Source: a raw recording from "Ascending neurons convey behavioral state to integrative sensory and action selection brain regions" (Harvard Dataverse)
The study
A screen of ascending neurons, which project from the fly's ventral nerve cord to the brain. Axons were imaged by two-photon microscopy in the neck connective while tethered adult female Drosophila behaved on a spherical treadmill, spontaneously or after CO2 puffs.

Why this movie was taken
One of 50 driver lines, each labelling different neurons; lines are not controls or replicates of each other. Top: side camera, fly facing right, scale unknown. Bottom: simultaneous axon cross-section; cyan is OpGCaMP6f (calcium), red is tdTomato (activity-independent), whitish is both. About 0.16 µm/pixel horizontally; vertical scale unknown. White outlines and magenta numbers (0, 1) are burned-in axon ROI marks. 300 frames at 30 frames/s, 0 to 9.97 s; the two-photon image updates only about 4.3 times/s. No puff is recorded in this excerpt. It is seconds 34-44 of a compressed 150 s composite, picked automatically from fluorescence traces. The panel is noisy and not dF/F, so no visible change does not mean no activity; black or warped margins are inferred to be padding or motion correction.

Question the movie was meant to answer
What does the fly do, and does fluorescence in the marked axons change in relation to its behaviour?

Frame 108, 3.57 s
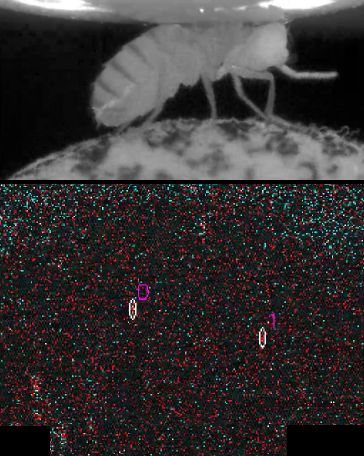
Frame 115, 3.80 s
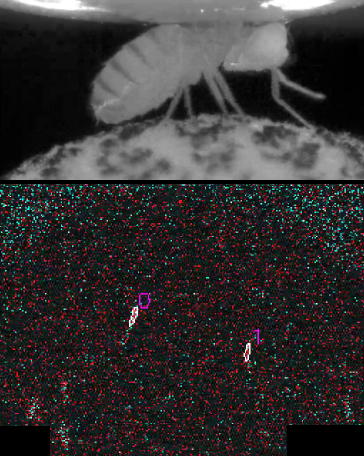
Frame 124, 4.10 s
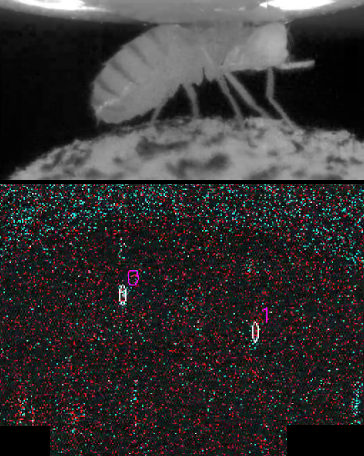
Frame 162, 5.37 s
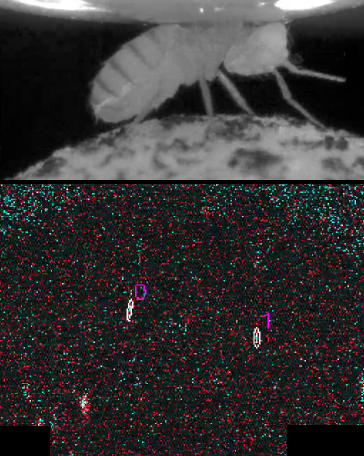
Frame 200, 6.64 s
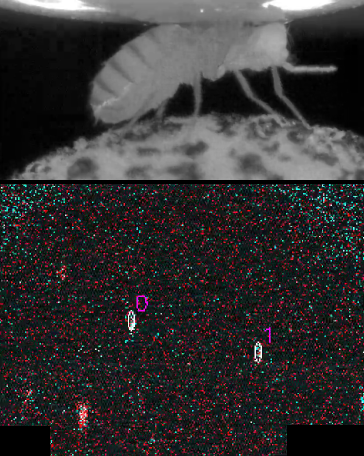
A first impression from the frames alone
Axon 0 calcium appears to follow an active walking state, not individual steps. Frames: OpGCaMP6f in axon 0 is low during the opening stand and the slow stepping after 1.7 s. It is higher from about 3.9 s, stays high from about 5.5 to 6.5 s, and returns stepwise to the standing level by about 7.2 s. tdTomato does not change in parallel on average. Signal stays high through the short stop near 5.8-6.0 s, with both forelegs planted, and through brief backward steps. Known: the indicator clears slowly and smooths firing. Inference: the cell may report walking vigour or a sustained locomotor state. The absence of a clear rise in slow stepping suggests a threshold, or a slow build-up. Noise, display scaling and tissue motion remain alternatives.

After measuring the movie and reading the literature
Neck nerve fibre brightens during brisk walking
In one ten-second clip of one fly, calcium in a neck nerve fibre is low at rest and clearly raised during the briskest part of a walking-and-turning bout, and less reliably in the next bout; this fits the walking signals the authors already describe, and the clip cannot tell speed, walking state and turn direction apart.

Nerve fibres that climb from the fly's nerve cord to its brain can tell the brain what the body is doing. The first reader proposed that one such fibre, axon 0 of line SS40619, signals an active walking state.

First, the limits. There is one fly, one clip, two walking bouts, 44 noisy image updates and no second movie of this line. The deciding tests, raw ratio traces over many bouts with recorded ball velocity, cannot be run. Graded coding of speed failed to hold in the second half of the clip alone.

What is seen: axon 0's calcium signal exceeded every one of 13 rest updates in 8 of 8 updates at about 5.1-6.9 s, 5 of 8 earlier in that bout, 6 of 9 in the second bout and 1 of 6 in the first stepping. A stricter measure, blind to the white outline, gave 7 of 8, 3 of 8, 3 of 9 and 1 of 6. The peak is therefore firm; the earlier onset and the second bout are weaker. The activity-independent label rose a little in the first long bout (p 0.08-0.10 against rest) but not in the second, and fibre position did not predict the signal.

The description changes in three ways. The partner fibre, axon 1, rises too, more weakly; they correlate at 0.68, or 0.38 by the stricter measure. The fly is mostly turning: ball flow has the depth profile of a turn, so the 'backward steps' are mainly turn reversals. The signal is already low by 6.93 s.

A threshold or separate sustained state is not required. The ball turned at about a third of its later rate in the first stepping, and a simple speed model predicts the weak signal there. By the stricter measure a binary walking state fits adequately too. The pause near 5.9 s is shorter than the indicator's decay of about 1 s. Single steps cannot be resolved at 4.3 images/s. Leftward-turn preference is suggested but not shown.

Could processing have made this? The clip is a compressed, contrast-set composite, its window was chosen from the authors' fluorescence traces, and the outlines hide part of each axon. Selection favours windows with visible changes, so the size and the apparent link to behaviour may be inflated. A general motion artefact is not excluded: other lines gave mixed results.

The nearest paper is the source itself, which reports that most ascending neurons encode walking or resting. It does not name SS40619 in its text; the Fig. 2d caption implies that this line is plotted (not viewed). Little is left as new. Conclusion, part inference: probably an ordinary locomotion-related ascending axon; its cause is untested.

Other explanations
1. Sustained walking state, with or without a threshold or slow build-up, the reader's view (about 20%). For: little rise in the first stepping (1 of 6 updates); state fits nearly as well as speed. Against: no threshold is required, and the second bout is high in its first update (frame 244).
2. Turn-direction signal (about 10%, overlapping). For: leftward yaw predicts axon 0 at r 0.60-0.66, rightward 0.20-0.21. Against: much of the rotation is leftward; tdTomato has a weaker bias of the same sign (up to 0.31); left- and right-turn updates average 84 (n=13) and 72 (n=8); the 0-minus-1 difference does not follow signed yaw (p 0.35-0.75). Left/right assumes an unmirrored image.
3. Tissue motion, focus, ROI misplacement or display processing (about 15%). For: ROIs deform at 97, 111, 160; tdTomato is somewhat raised in the first long bout (p 0.08-0.10 against rest); a halo measure outside the outline showed no usable signal. Against: ROI position does not predict cyan, the cyan-minus-red gain is 7 of 8 at the peak, and partial r with speed given tdTomato is 0.59. Other lines are mixed: cyan followed ball motion little in SS25469 and SS45363, weakly in one of two R87H02 ROIs (0.40), and followed leg motion in three of four SS41605 ROIs, where a slow rise confounds it.
4. Leg feedback rather than command: leg-motion energy correlates almost equally (0.54-0.60); not separable.
5. Single steps cannot be tested at 4.3 updates/s, so 'not individual steps' is not a finding.

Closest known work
Nearest: PMC10076225 (opened in passages), the source paper: walk ANs (SS29579) follow walking epochs with synchronous pairs; turn ANs (SS51046) show a left-right difference with turning. Same: AN calcium rises with walking, same method and dataset. Differs: other lines; SS40619 is not named in the text. Left as new: only a description of this one clip, probably already covered by Fig. 2d.
PMC6197219 (opened in passages): connective imaging; A1 descending neurons linked to walking and turning with left-right correlation about 0.53; dorsal moonwalker ascending pairs. Same: method, partly correlated locomotor pair. Differs: other neurons, some descending.
PMC10168698 (opened in passages): brain-wide activity follows walking, some components follow turning, ascending neurons proposed as a source. Differs: brain, not neck axons.

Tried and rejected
Outline detection by connected components failed in most updates; replaced by template matching. A halo measure outside the outline gave no usable axon signal. Frame-to-frame horizontal ball shift mixes pitch with yaw; replaced by a three-rotation sphere fit. Pitch-only and yaw-only fits are hard to tell apart by match quality (synthetic test), so the depth profile of flow was used. Displacement as the cause: no support. Left-right difference coding: not found. Threshold: not needed. Graded speed as a firm conclusion: withdrawn after the outline-free and second-half tests. A search on the line name found no other paper on it.

